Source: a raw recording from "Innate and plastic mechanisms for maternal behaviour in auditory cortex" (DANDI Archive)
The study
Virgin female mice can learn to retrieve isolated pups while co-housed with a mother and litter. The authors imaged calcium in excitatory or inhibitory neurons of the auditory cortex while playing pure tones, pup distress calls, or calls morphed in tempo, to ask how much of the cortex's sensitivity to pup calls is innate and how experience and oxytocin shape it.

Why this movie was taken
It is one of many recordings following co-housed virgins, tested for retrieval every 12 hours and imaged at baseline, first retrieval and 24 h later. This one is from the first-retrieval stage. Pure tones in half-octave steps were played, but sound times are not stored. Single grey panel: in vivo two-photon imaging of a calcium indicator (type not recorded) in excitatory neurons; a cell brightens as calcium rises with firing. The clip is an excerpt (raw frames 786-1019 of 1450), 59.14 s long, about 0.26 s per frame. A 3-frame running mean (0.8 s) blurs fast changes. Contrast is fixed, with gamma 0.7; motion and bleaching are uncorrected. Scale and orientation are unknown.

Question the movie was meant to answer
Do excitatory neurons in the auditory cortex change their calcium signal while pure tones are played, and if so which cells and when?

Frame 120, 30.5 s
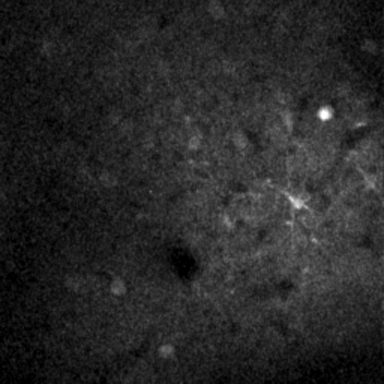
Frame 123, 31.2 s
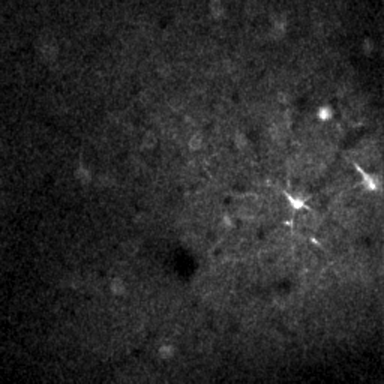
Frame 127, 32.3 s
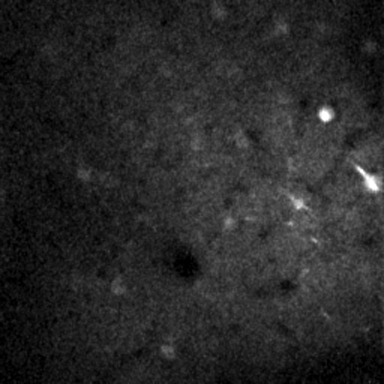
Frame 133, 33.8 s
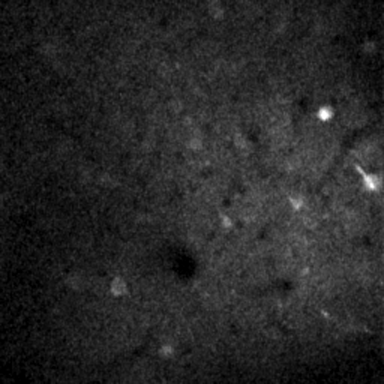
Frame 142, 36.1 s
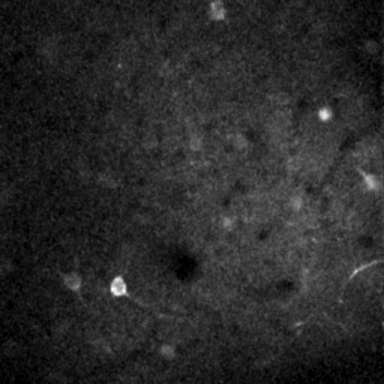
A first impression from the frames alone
The same set of cells and neurites lights up together at about 31 s and again at about 56.5 s, while other events recruit other sets. Seen: around 30.2-31.7 s and again at 55.6-57.5 s the inner-end soma, right-edge soma and process, segment plus spot, short neurite beside the round cell and soma near the top all brighten within about 1-2 s. The order differs: the inner-end cell leads the first time and the right-edge cell the second. The start of the clip (0-1.5 s) may be a partial third case, with the inner-end cell bright and fading while the right-edge cell and a soma near the top rise. Events at 36 s (angular cell, outer partner, curved neurite, top-edge soma) and at about 40 s (outer partner, round cell, bottom soma) recruit mostly different elements. Inference: the membership may repeat because one tone was replayed to cells sharing tuning, or because a spontaneous cortical assembly recurred. The notes report shared timing but not repeated membership. With two clear cases, chance overlap among a few very active cells is possible.

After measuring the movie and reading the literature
Two brain cells brighten together twice
In a mouse's hearing cortex, two nerve cells and one fine fibre brightened together twice, 26 seconds apart, but most other members of the two events differed and two repeats cannot rule out chance.

First, what could not be tested: tone times are not stored and only 232 of 1450 frames are available, so neither a tone response nor a spontaneous assembly can be shown. The tests that could be run give a mixed answer.

In the auditory cortex of a co-housed virgin mouse, two excitatory neurons brighten strongly and nearly together at about 31 s and 56.5 s: the inner-end cell by 1.79 and 1.70 dF/F, the right-edge cell by 2.56 and 2.29. A short neurite by the round cell joins in 2 of 2 events. Frame shifts of about one pixel, stable brightness and no duplicated frames argue against an artefact. The 0.8 s running mean blurs order but cannot make a repeat 26 s later.

'The same set' is too strong. The soma near the top is mainly two neighbours, the lower at 31 s and the upper at 56.5 s. Each event has private members. The segment lights at five times, and the spot has no onset at 56.5 s. Only two cell bodies are shared. The right-edge cell shares 2 of its 5 onsets with the inner cell; counting small rises, the inner cell shares 2 of 4. The order reversal is a tie at half-rise in the second event.

Is this overlap more than chance? With every structure separate, shuffles give p 0.03-0.04 for a narrow window and 0.08-0.22 for a wider one; the two cells alone give 0.065-0.16. Treating segment and spot as the inner cell's dendrites gives 0.06-0.86, and cell bodies alone 0.20-0.77. Grouping segment and spot pieces as one separate unit gave p 0-0.034 in five of six settings, and automated units 0.03. No correction was made for these choices. The segment touches the inner cell's descending process, so the dendrite reading is plausible but unproved.

Twenty-four hours later the same two cells, found by aligning the field, fired mostly separately during pup calls: one weak inner rise came within 1 s of a right-edge onset, the large one did not. No merged-unit overlap beat shuffles in 0 of 3 other movies, though unmerged ROIs did in two.

The best explanation, inferred, is variable activity of partly co-tuned or arousal-coupled neurons, with chance close behind. Changing subsets on repeats of one tone are known (PMC12685297), as are variable A1 ensembles under half-octave tones (PMC6737089). The source paper could not be opened, and the record does not mention this. Nothing is left as new beyond one pair of events in one mouse.

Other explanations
1. Chance overlap of a few active cells (about 38%). For: 2 of 5 right-edge onsets shared; pair p 0.065-0.16; somata-only tests not significant; ROIs were hand-picked, which favours the claim. Against: some narrow-window tests and automated units (p 0.03, ROIs 0.057) fall below or near 0.05; a fixed-pair hypergeometric test gave 0.028, but the pair was chosen after seeing it.
2. One neuron's soma and dendrites counted as several members (contributes, not exclusive; about 50% for segment/spot belonging to the inner cell). For: segment touches the descending process at frames 123 and 224; frame-difference correlations inner-segment 0.52, segment-spot 0.79; right-edge soma and process are one cell by eye. Against: segment and spot light without the inner soma; frame 192 joins them by a neurite not visibly crossing a bright soma. The parent of the neurite by the round cell is unknown.
3. A specific recurring spontaneous assembly (about 9%). For: two shared somata. Against: no silent block, differing members, mostly separate firing 24 h later.
4. Motion, focus or display artefact (under 3%). Shifts at most 1.1 px; neighbouring cells at (196,141) and (240,140) did not rise at 31 s beyond z 3.8.

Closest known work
NEAREST: PMC12685297 (opened, passages): states that repeats of one tone recruit different subsets of co-tuned auditory cortex neurons, i.e. partial overlap with changing members. Differs: known tones, holographic stimulation.
PMC6737089 (opened, passages): two-photon imaging of A1 in awake mice with half-octave tones repeated 5 times at 4-6 s intervals; ongoing and evoked ensembles of variable size, some strongly coordinated neurons. Differs: stimulus times, large samples, ensemble size analysed.
PMC8376248 (opened, passages): recurring ensembles in visual cortex tested by circular-shift surrogates and Jaccard similarity.
PMC13326863 (opened, passages): auditory cortex subsets modulated by spontaneous or tone-triggered whisking.
PMC4697675 (opened): abstract on discrete local population states in mouse auditory cortex; mainly a model.
LEFT AS NEW: nothing beyond this one pair of events in one mouse.

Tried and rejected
Same-soma reading of the top cell: rejected, mainly two neighbours. Periodic tone clock from onsets: best period 6.38 s, p 0.12. Automated overlap with shuffles in four movies. Threshold, window and merging varied: significance depends on these choices, and no correction was made for trying several. Hand-picked ROIs bias toward the claim. Not runnable: full raw recording, tone alignment, silent blocks.

